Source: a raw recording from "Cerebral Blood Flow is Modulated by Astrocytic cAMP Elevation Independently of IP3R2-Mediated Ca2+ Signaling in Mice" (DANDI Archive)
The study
Astrocytes wrap the brain's blood vessels. The authors ask whether raising astrocyte cAMP changes vessel diameter, and whether this needs calcium release through the IP3 receptor type 2 (IP3R2). bPAC, a bacterial enzyme that makes cAMP under blue light, is expressed in mouse cortical astrocytes by AAV.

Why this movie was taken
It is one of many recordings comparing IP3R2 knockout and wild-type mice; nobody chose it for what it shows. Awake female IP3R2 knockout, 16 weeks; somatosensory cortex from above, one-photon macroscope. Albumin-mScarlet labels plasma, so surface vessels are bright; vessel types are not labelled. Left: fluorescence. Right: smoothed change from the first 14 s (grey none, white brighter, black dimmer, ±5%). Bright lines on both walls mean widening, dark lines narrowing, one of each movement. Blue light 14.2 to 15.2 s; its leak can dim all vessels. Clip 0 to 89.4 s, 150 frames about 0.6 s apart, each averaging 3 raw frames; an excerpt of a longer recording. Sideways shifts were corrected and broad brightness changes divided out; bleaching may still brighten vessels slowly. Scale not recorded.

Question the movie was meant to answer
In a mouse lacking IP3R2, does surface vessel diameter change after the light pulse, and if so in which vessels, in which direction and when?

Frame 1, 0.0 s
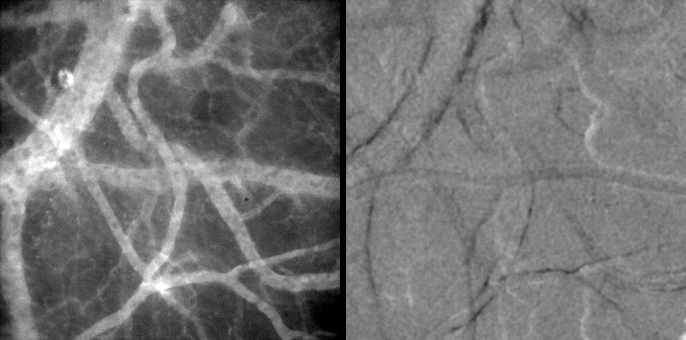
The pial vessels here lie over astrocyte-rich cortex. Arteries feed penetrating arterioles, and veins collect the returning blood. Smooth muscle sets arteriolar diameter; astrocyte endfeet wrap vessels within the tissue and can influence that tone. Blue light at 14.2 s will drive bPAC to raise astrocyte cAMP while IP3R2, the main route for calcium release from astrocyte stores, is missing. A diameter change locked to the light would therefore argue that this receptor is not essential.

The network is perfused with albumin-mScarlet plasma and still unstimulated. The broad trunk and its wide, nearly transverse branch are probably veins. The slender, smooth-walled vessel that crosses over that branch and joins a branching node is probably an artery, judged by shape alone.

Tone and flow already fluctuate in this awake animal. The presumed artery is about 2 to 4% narrower than its 14 s average, with dark lines mainly along one wall, so slight displacement contributes. The trunk is dark along both margins and its plasma column is about 2.5% narrower, both edges having moved inward. Such joint venous narrowing could follow a passing movement or pressure change, neither of which is measured. A small winding tributary is brighter along its length, and the bright streak continues along one side of the transverse vessel, which suggests plasma-rich blood streaming unmixed into a vein. None of this can be a light response, so it sets the baseline variability.

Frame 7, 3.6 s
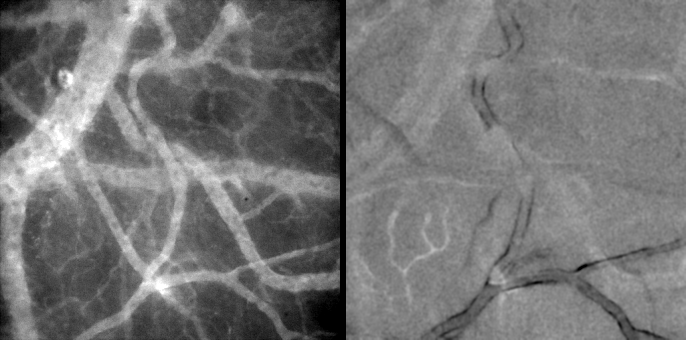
The arterial tree briefly widens and then narrows before any light arrives, so its tone is changing spontaneously. By 1.8 s paired bright lines follow both walls of the presumed artery, from its winding upstream stretch through the node into the branches beyond, and the tree is about 11% wider than baseline. The dilation is fading at 2.4 s, and by 3.0 s the whole tree is already about 3 to 5% narrow, upstream limb and branches together. By 3.6 s both walls are dark along most of the tree, which is 9 to 10% narrower, with a dimmer lumen in the branches, as expected from a thinner plasma column.

The broad trunk behaves differently: it recovers from its initial narrowing to about 1.5% wide at 2.4 s, with bright margins, and then brightens across its lumen without narrowing alongside the artery. The transverse vessel shows no matching paired narrowing either, which strengthens the artery and vein assignments made from shape. Smooth muscle probably relaxed and then contracted, perhaps under fluctuating arousal, although a passive pressure change could contribute. Small tributaries brighten along their length about 2 s after the dilation peak, probably from more plasma and fewer red cells. A light response must stand out against these swings, which reverse within about 2 s.

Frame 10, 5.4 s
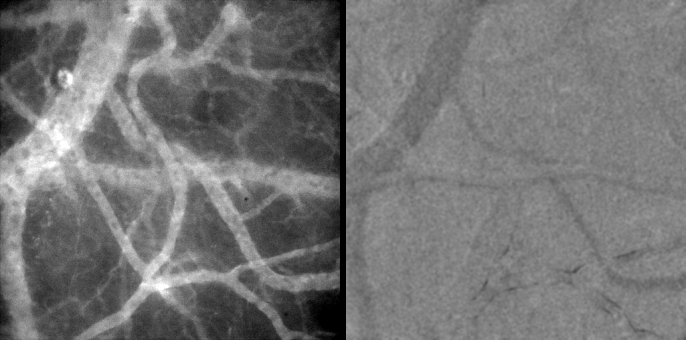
The presumed arterial tree is relaxing back toward its baseline diameter, still before any light. It is still about 10% narrow at 4.2 s, with both walls dark. The winding upstream stretch has largely recovered by 4.8 s, at about 3% narrow, while the branches beyond the node are still about 7% narrow; their dark edges shrink to fragments at 5.4 s. The narrowing began together along the tree but leaves the branches last, so tone may recover more slowly there.

The presumed veins change in a different way. The transverse vessel carries a brighter stream at 4.2 s, soon after its small tributaries brightened, which fits plasma-rich blood draining into it. By 5.4 s that streak has faded, and the broad trunk and the oblique branch have dimmed across the lumen without paired wall lines. That suggests more red cells displacing or masking labelled plasma, rather than narrowing, perhaps as flow redistributes after the arterial swing; a small change in vessel depth could also contribute.

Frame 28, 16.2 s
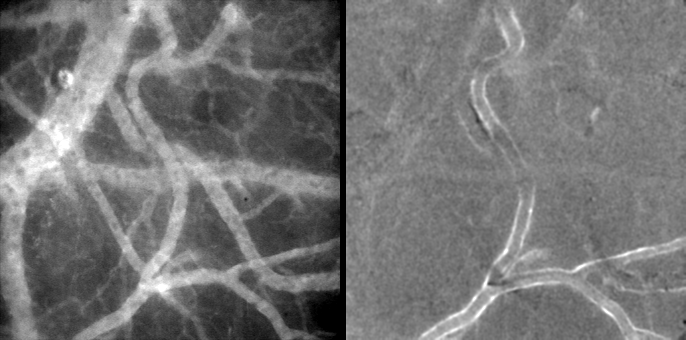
The presumed arterial tree is now about 17% wider than baseline, larger than any earlier swing. Paired bright lines follow both walls at 16.2 s, from the winding upstream stretch through the node into the branches, while the trunk and transverse vein show no matching pair. Smooth muscle has therefore probably relaxed along the whole visible path.

Timing alone does not establish the cause. The tree had narrowed slightly near 6 s, widened by 4 to 7% between 8.4 and 11.4 s, and narrowed by about 7% at 12.6 to 13.2 s. It was already relaxing before the light: near baseline at 13.8 s, slightly wide at 14.4 s and 9% wide at 15.0 s. Part of this dilation is thus the next spontaneous upswing. Its size, about one and a half times the 11% widening near 2 s, leaves room for something the light added. Astrocyte cAMP acting without IP3R2 is one candidate. Arousal is another, and so is light itself, which relaxes arteriolar smooth muscle in anaesthetised mice carrying no light-sensitive protein (PMC5290324). A dilation that outlasts the earlier swings would favour a light response of some kind.

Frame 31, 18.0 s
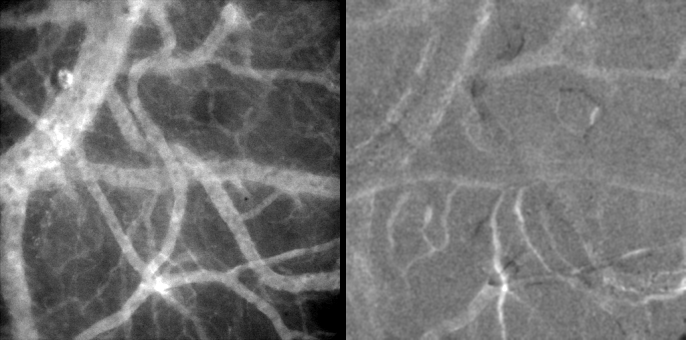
The presumed arterial tree has given up its dilation within about 2 s of its peak, yet this widening was both larger and longer than the earlier ones. It lasted about 3 s at half height, against little more than 1 s for the swing near 2 s. Smooth muscle tone probably recovered: both walls stay bright through 16.8 s, the upstream stretch fades first at 17.4 s while the limb and branches are still 11 to 12% wide, and by 18.0 s the tree is back near baseline, with dark fragments along one branch. The brief course argues against sustained relaxation by astrocyte cAMP. The unusual size and length make an added effect of the light or of arousal plausible, although a slower response could still follow.

As the artery recovers, small tributaries brighten as single streaks converging on the transverse vein, one passing through the node region. The same order followed the dilation near 2 s, so plasma-rich blood is probably arriving after a delay of about 2 s, perhaps because red-cell entry fell. The trunk now has bright margins on both sides: its edges have moved apart and its plasma column is about 2% wider than baseline. Slight venous widening is therefore likely, although unmixed streams along the walls may add to the brightness.

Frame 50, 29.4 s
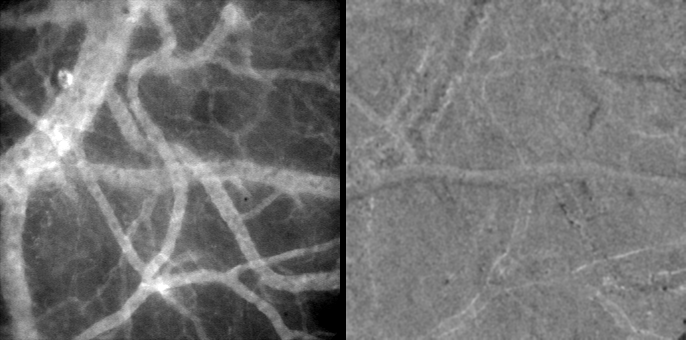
The presumed artery swings into a deep constriction and then keeps oscillating around its baseline. Smooth muscle probably contracts first upstream, where the artery is about 11% narrow at 18.6 s, and the whole tree stays 8 to 13% narrow from 19.2 to 20.4 s. This narrowing lasts longer than the one at 3.6 s and looks like the rebound of a larger dilation. The tree is near baseline at 21.6 s, about 7% wide at 26.4 s, equally narrow at 28.2 s and slightly wide again at 29.4 s. These later reversals resemble the pre-light swings, so vasomotion or fluctuating arousal explains them better than a lasting cAMP effect.

The trunk does not follow these swings. Its paired bright margins persist throughout, and it stays about 2 to 3% wider than baseline, as expected of a compliant vein holding more blood after the arterial dilation. An active venous change or a small shift in depth remains possible.

Plasma-rich blood brightens the fine vessels and tributary at the node most strongly at 18.6 s, about 2 s after the arterial peak, as constriction begins. It then strengthens the transverse vein's marginal streak. The tributary carries further pulses at 23.4 and 25.2 s, with no matching venous diameter change.

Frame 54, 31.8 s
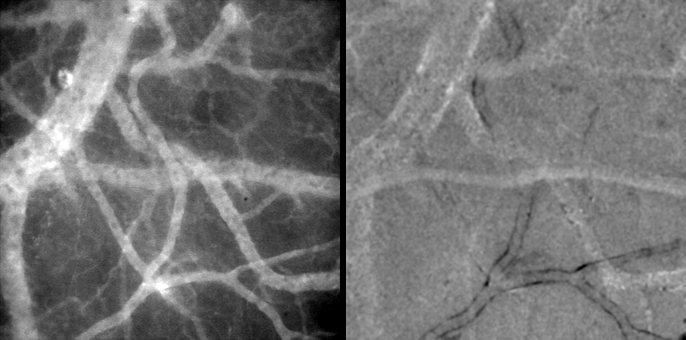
The presumed artery dilates and then constricts quickly, and the swing involves the whole visible tree about equally. Smooth muscle relaxes further first: paired bright lines mark a 5 to 8% widening at 30.0 to 30.6 s, upstream and in the branches alike. It then probably contracts, because the dilation is gone by 31.2 s, and by 31.8 s the tree is 7 to 9% narrow, with both walls clearly dark around the node and branches and patchier lines at the upstream bends. So even a movement along the artery fits a common change of tone or pressure better than a signal spreading from one point.

A full reversal within about 1.2 s, much like the swings before the light, does not look like one slow build-up of astrocyte cAMP. Vasomotion is the simplest reading; an arousal-linked noradrenergic burst is possible, though neither arousal nor noradrenaline is measured here.

The trunk remains about 3% wide through both arterial phases, so its widening is slow and separate. A tributary near the node brightens briefly at 31.2 s, as the oblique and transverse veins begin to brighten across their lumens, which fits plasma-rich blood following the dilation.

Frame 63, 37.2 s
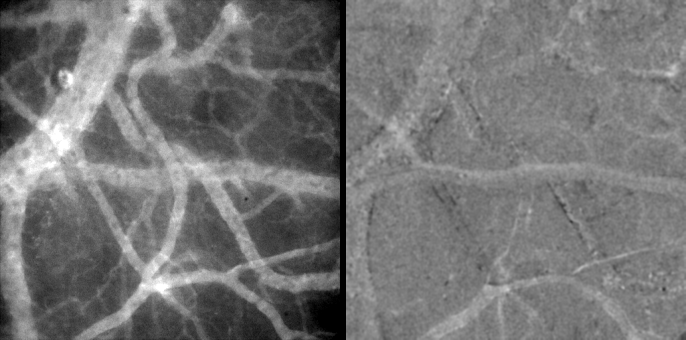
The presumed artery relaxes from its constriction and then makes only small swings around baseline diameter. Smooth muscle tone falls quickly: both walls are still dark around the node and branches at 32.4 s, but by 33.6 s the dark lines are gone and faint bright edges appear. Slight widening, 4 to 5% in the lower limb and branches, is present near 34.8 s, then fades until the branches are about 3% narrow at 36.0 s. At 36.6 s the upstream stretch and lower limb are 5 to 6% wide while the branches are near baseline, so segments can briefly differ.

At 37.2 s the node and lower branches brighten across the lumen, with fine vessels fanning out from the node. Paired wall lines are weak there, so more plasma per volume is likelier than strong dilation.

About 22 s after the light, the artery shows no sustained change, but three vessels without its rhythm do. The trunk has stayed about 2% wide. The slender limb that approaches the node from the trunk has slowly lost about 5% of its width, with faint dark lines on its walls. The oblique vein, darker along one wall, is about 2 to 3% narrow and its far edge has moved inward. Slow, slight narrowing of these two is therefore beginning, although a shift of streams within them could contribute.

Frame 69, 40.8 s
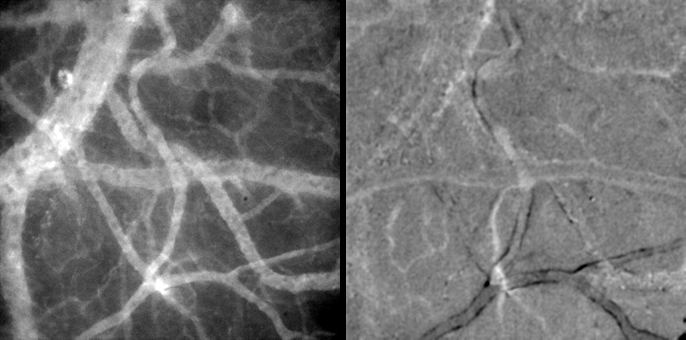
The presumed artery widens modestly, then constricts sharply about 25 s after the light pulse. Smooth muscle relaxes first: paired bright lines mark a 5 to 7% widening at 38.4 to 39.0 s, from the upstream limb through the node into the branches. By 39.6 s the dilation is gone. At 40.2 s the whole tree is 8 to 10% narrow, and it reaches 11 to 12% at 40.8 s. Upstream limb and branches narrow together, and the switch again takes about 1.2 s, so vasomotion or an arousal-linked burst fits better than a delayed cAMP effect, which cannot be excluded.

Plasma-rich blood also drains visibly: fine vessels at the node brighten at 39.6 to 40.2 s, about 1 s after the dilation, and the bright front climbs the tributary to reach the transverse vein by 40.8 s. That vein loses its broad brightness and gains thin bright margins, probably fresh streams hugging its walls, although slight widening is possible. The artery's lumen brightens just above the crossing without narrowing visibly, so constriction is uneven there or masked by brighter plasma.

The trunk remains 2 to 3% wide, while the oblique vein and slender limb stay about 3 to 5% narrow whether the artery is wide or constricted.

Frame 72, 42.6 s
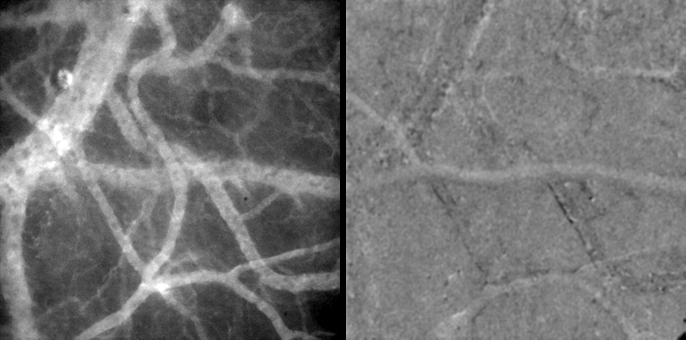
The presumed artery relaxes back to baseline, so the sharp constriction lasts only about 2 s. Smooth muscle tone probably falls along the whole tree, but not at one rate: at 41.4 s the upstream limb is about 5% narrow and the branches 10%, and by 42.0 s the upstream limb is at baseline while the branches remain about 6% narrow. At 42.6 s one branch is faintly dark on one side and bright on the other, which suggests slight displacement more than a real diameter change. The branches again recover last, and this fast reversal, about 27 s after the light, still shows no sustained arterial effect.

Plasma-rich blood clears from the tributary and node by 42.0 s, while the transverse vein's two bright margins give way to a single stream that broadens, which supports streaming over widening in that vein. The bright patch in the artery above the crossing is gone by 41.4 s, as expected of passing plasma. A small vessel joining the trunk then brightens, suggesting delayed drainage from another territory.

The oblique vein dims and is now about 3% narrower than baseline, with one wall clearly dark and the other edge having moved very little. Slight narrowing is therefore present even though the dark lines are not yet paired.

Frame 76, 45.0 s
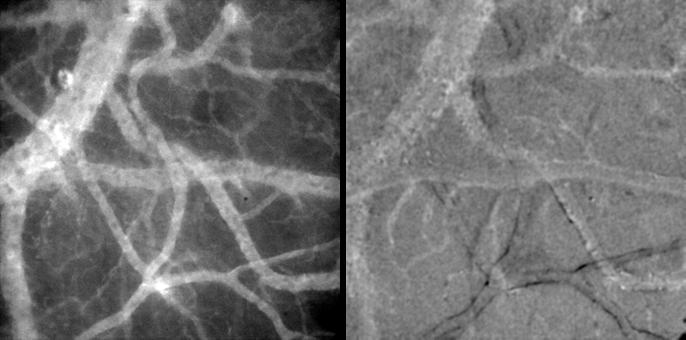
The presumed artery dilates and then constricts again, about 28 to 30 s after the light. Smooth muscle probably relaxes first: both walls turn bright in the lower limb, node and branches at 43.2 s, and at 43.8 s the tree is 4 to 8% wide, with thinner lines upstream. The dilation is gone by 44.4 s, and by 45.0 s both walls are dark through the same segments and the tree is 6 to 9% narrow. So fast a reversal along the tree could include a passive pressure change, perhaps with movement or arousal. It again shows no sustained cAMP effect on the artery.

Plasma-rich blood follows the dilation in order. Fine vessels at the node and the next branch point brighten sharply at 44.4 s, then fade as tributaries, the oblique vein and the trunk brighten at 45.0 s. This supports drainage within about 1 s of dilation here.

The veins' slower calibre changes continue underneath. The oblique vein is now 4 to 5% narrow and keeps its dark wall while its lumen brightens, so slow narrowing fits better than displacement, which would leave its width unchanged. The trunk's earlier widening is shrinking, from about 3% at 41.4 s to 1% at 45.0 s.

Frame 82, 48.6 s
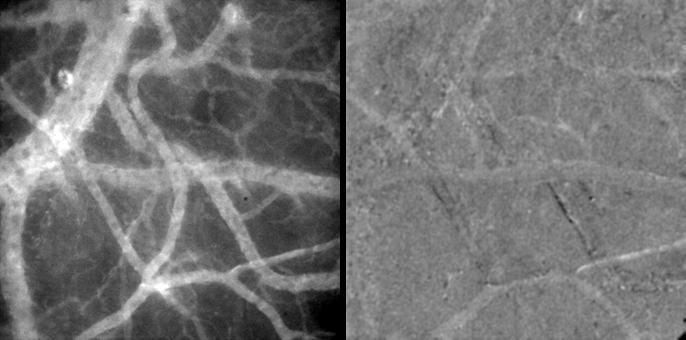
The presumed artery lets go of its constriction in two steps, with a second contraction between them. Both walls are fainter at 45.6 s and nearly clear at 46.2 s, then darken again at 46.8 to 47.4 s, when the tree is 4 to 7% narrow, and clear once more by 48.0 s. At 48.6 s the branches are slightly brighter across the lumen, strongest in the side branch, which fits more plasma or mild widening. Smooth muscle tone probably wavered, perhaps with arousal or pressure. About 33 s after the light there is still no sustained change in the arterial tree.

The slender limb that approaches the node behaves differently. It is 5 to 7% narrow, with paired dark lines persisting to 48.6 s, clearest just below the transverse vein, and it does not widen and narrow with the artery. That independence argues against a second arterial feeder; it may instead be a vein passing beneath the node.

The trunk's broad brightness fades by 46.2 s, and the transverse vein's stream weakens by 48.6 s, as expected when the plasma-rich blood drains. The oblique vein is still 4 to 5% narrow. Its dark line remains stronger on one wall, but its width has kept falling, so slight narrowing is likelier than displacement alone.

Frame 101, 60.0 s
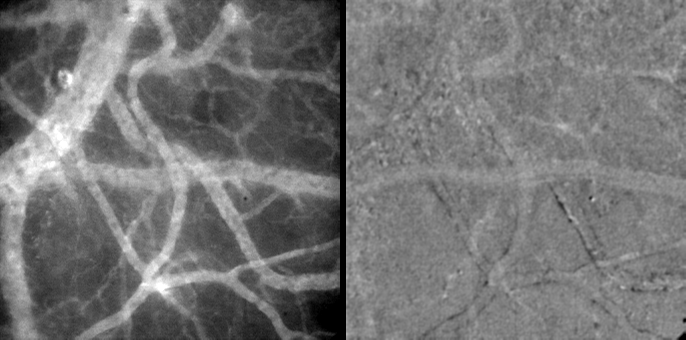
The presumed artery dilates once and then constricts at least three times, about 36 to 44 s after the light began. Smooth muscle probably relaxes along the tree first: paired bright lines at 50.4 s lead to a 6 to 9% widening at 51.0 s. The walls are dark at 52.2 s, about 6% narrow, and darkest at 54.6 s, 9 to 12% narrow. They clear by 56.4 s, the tree narrows again by 7 to 10% at 58.2 s, and only faint lines are left at 60.0 s. The oscillation repeats roughly every 7 to 8 s, close to the rhythm of about 0.1 Hz described for arterial vasomotion elsewhere (PMC12096159), and that fits better than a steady cAMP effect.

The slow changes run the other way in different vessels. The trunk has returned to its baseline width by about 50 s, ending a widening of roughly half a minute. The slender limb stays about 6% narrow even while the artery dilates, and the oblique vein reaches about 6%. The oblique vein keeps its dark wall and, by 58.2 to 60.0 s, gains a fainter opposite line, as both of its edges draw inward. Slow venous narrowing is now the better reading.

Plasma-rich blood climbs the tributary into the transverse vein's margin at 58.2 s and has mostly passed by 60.0 s.

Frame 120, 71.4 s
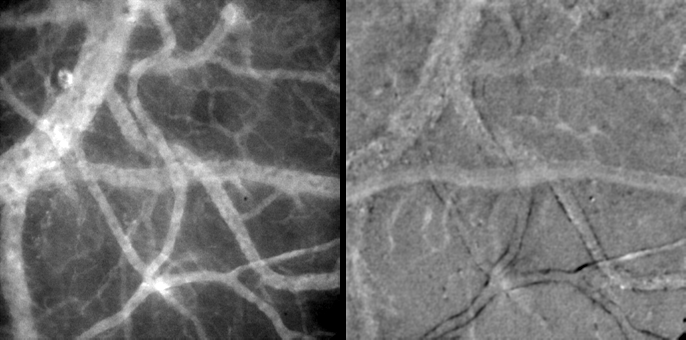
The presumed artery keeps oscillating, ending in a clear dilation-to-constriction swing about 57 s after the light began. Smooth muscle probably relaxes mildly at 61.8 to 62.4 s, contracts weakly at 63.0 to 63.6 s, eases, and contracts again at 65.4 to 66.0 s. At 69.0 s the tree is 6 to 8% wide, with paired bright lines from the lower limb through the node into the branches; by 71.4 s it is 8 to 11% narrow, with both walls dark, most strongly where the side branch begins. These swings are no larger than those before the light, so neither a sustained cAMP effect nor a late change in their size is evident.

Plasma-rich blood brightens a vessel at the node at 63.6 s, about 1 s after the mild widening, and a winding tributary at 67.8 s, before the strong dilation peaks, so not every pulse follows a large swing. By 71.4 s fine vessels, the trunk and the transverse vein brighten without clear widening.

The oblique vein now has dark lines on both walls and has lost about 7% of its width, with both edges drawn inward and as sharp as before. Slow narrowing of its plasma column is therefore likely, and a change of focus or a shift sideways is not. The cause is unknown.

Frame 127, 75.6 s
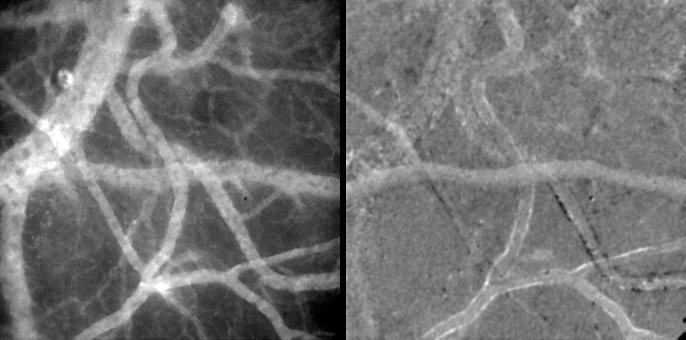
The presumed artery swings from constriction to dilation along its whole visible path, about 60 s after the light. Smooth muscle probably stays contracted through 72.0 s and eases only partly: both walls remain dark, though fainter, at 73.2 s, when the tree is still 6 to 9% narrow. It is near baseline at 73.8 s and 3 to 5% wide at 74.4 s, with the upstream stretch slightly ahead of the branches, then 7 to 9% wide along its length at 75.6 s. A reversal this fast and nearly simultaneous fits renewed vasomotion or arousal better than a sustained cAMP effect.

Plasma-rich blood passes twice. A tributary brightens at 72.0 s, during constriction but about 3 s after the last dilation peak, so it may be a late consequence of that dilation. Fine vessels at the node then flare at 74.4 s, as dilation is only starting, and the tributary and the transverse vein's margin follow at 75.0 s. The second pulse loosens the idea that drainage simply trails dilation.

The oblique vein keeps dark lines on both walls through both arterial phases, at about 7% narrow, even as its lumen becomes less bright. Slow, slight narrowing therefore explains it better than central streaming, though a cause linked to the light is unproven.

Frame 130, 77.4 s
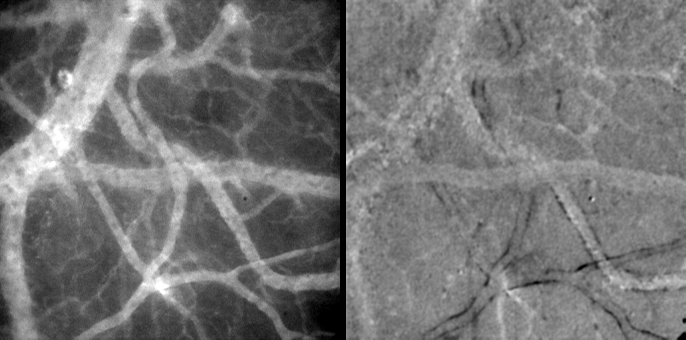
The presumed artery gives up its dilation and constricts along nearly its whole visible path, about 62 s after the light pulse. Smooth muscle probably contracts quickly: paired bright lines persist at 76.2 s, are lost by 76.8 s, and by 77.4 s both walls are dark from the lower limb through the node into the branches, with distinct dark pairs at the upstream bends and the tree 7 to 11% narrow. The upstream stretch is slightly ahead, about 4% narrow at 76.8 s when the rest is near baseline, so the branches do not lead. Another reversal within about 1.2 s fits vasomotion, arousal or a pressure change better than steady cAMP.

Plasma-rich blood brightens small tributaries above the transverse vein from 76.2 s, then fine vessels fanning from the node by 77.4 s. That is as the artery constricts but also about 2 s after its dilation peak, so a delayed effect of the dilation is likely.

The oblique vein's lumen brightens while both walls stay dark, and it is about 8% narrow. The tissue beside it brightens in step as the artery constricts, so this lumen change need not mean central streaming; slow narrowing remains the better reading.

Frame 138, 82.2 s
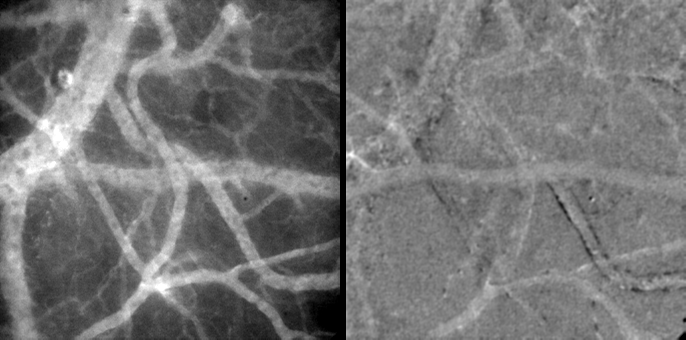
The presumed artery holds its constriction briefly, relaxes, tightens weakly once more and ends near or slightly above baseline diameter, about 68 s after the light. Smooth muscle is probably still contracted at 78.0 s, when both walls remain dark into the branches while brighter plasma fills the limb at the venous crossing. The dark lines are gone by 79.2 s, return faintly at 80.4 s and clear by 81.6 s. At 82.2 s the node and branches brighten mostly across the lumen, so plasma content may contribute as much as mild widening. These short swings still show no sustained arterial response.

The tributary darkens along its length at 78.0 s, then carries a bright stream into the transverse vein's margin at 81.6 s, as expected if red-cell-rich and plasma-rich blood alternate.

The oblique vein keeps both dark walls while its lumen dims. That again favours slow, slight narrowing over central streaming alone, with its cause unresolved.

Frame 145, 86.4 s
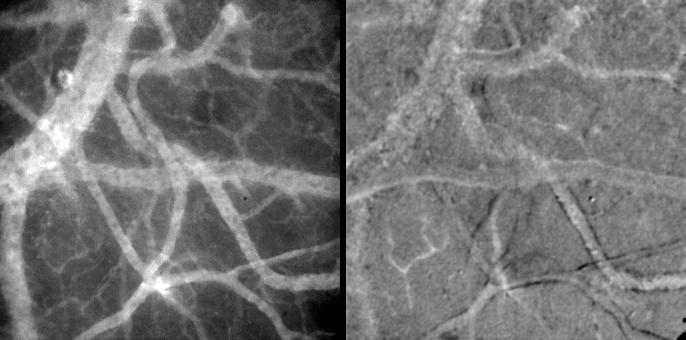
The presumed artery dilates along its whole visible path and then constricts, about 70 to 72 s after the light, and this time the veins change first. From 82.8 to 84.6 s the trunk is dark along both margins around a brighter lumen. Its plasma column is about 3% narrower, its continuation beside the tissue patch below is up to 7% narrower, and the oblique vein reaches about 12%. All recover by 85.2 s. Smooth muscle of the artery probably relaxes as this happens: the tree is about 5% wide at 84.0 s and 11 to 12% wide at 85.2 s, then narrow again from the upstream limb to the branches at 86.4 s, with a short dark pair at one upstream bend.

A brief venous squeeze just before arterial dilation is what movement could produce: in other awake mice, locomotion lowers blood volume in large draining veins before arterial volume rises (PMC11931294). Movement is not measured here, so this is a guess, but it fits such a swing better than sustained cAMP.

Plasma-rich blood follows the peak. Fine vessels at the node flare at 85.8 s while a nearby tributary darkens, probably with red cells. By 86.4 s a bright front climbs beside it, and a separate branching venule and the upper veins brighten. The oblique vein partly refills, from about 12% to 9 or 10% narrow, as its dark walls weaken.

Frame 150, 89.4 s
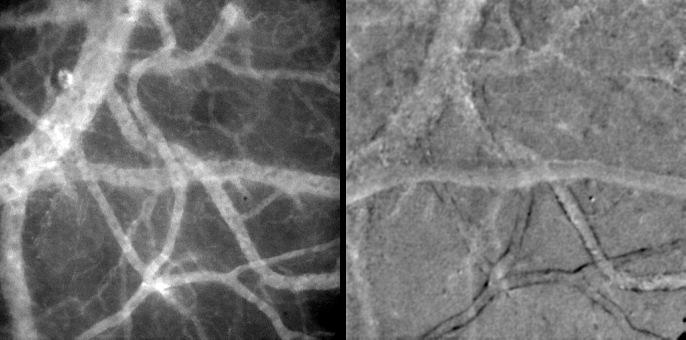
The presumed artery deepens its constriction, eases and tightens again, ending the clip narrowed about 74 s after the light pulse. Smooth muscle probably contracts hard by 87.0 s, when both walls darken from the lower limb through the node into the branches, a dark pair persists at an upstream bend, and the tree is 11 to 12% narrow. Tone falls partly by 88.2 s, but the dark pairs return at 88.8 s and the tree is about 10% narrow at 89.4 s. This equals earlier troughs, so it is probably one more phase of the oscillation.

Plasma-rich blood crosses the branching venule: its flare is gone by 87.0 s as short feeders beneath the transverse vein brighten, about 2 s after the dilation peak. A weaker version repeats at 88.8 to 89.4 s, during constriction.

The oblique vein's two dark walls strengthen again and it ends about 10% narrower than baseline; the slender limb is about 4 to 6% narrower. The trunk is within about 1% of its baseline.

Overall, the artery in this IP3R2 knockout widens most just after the light, rebounds, and then swings as it did before, with no sustained change. Slow changes occur in veins: the trunk widened for about half a minute after the light, and the oblique vein and slender limb narrowed gradually. A cAMP effect on any of them can be neither shown nor excluded without comparison recordings.

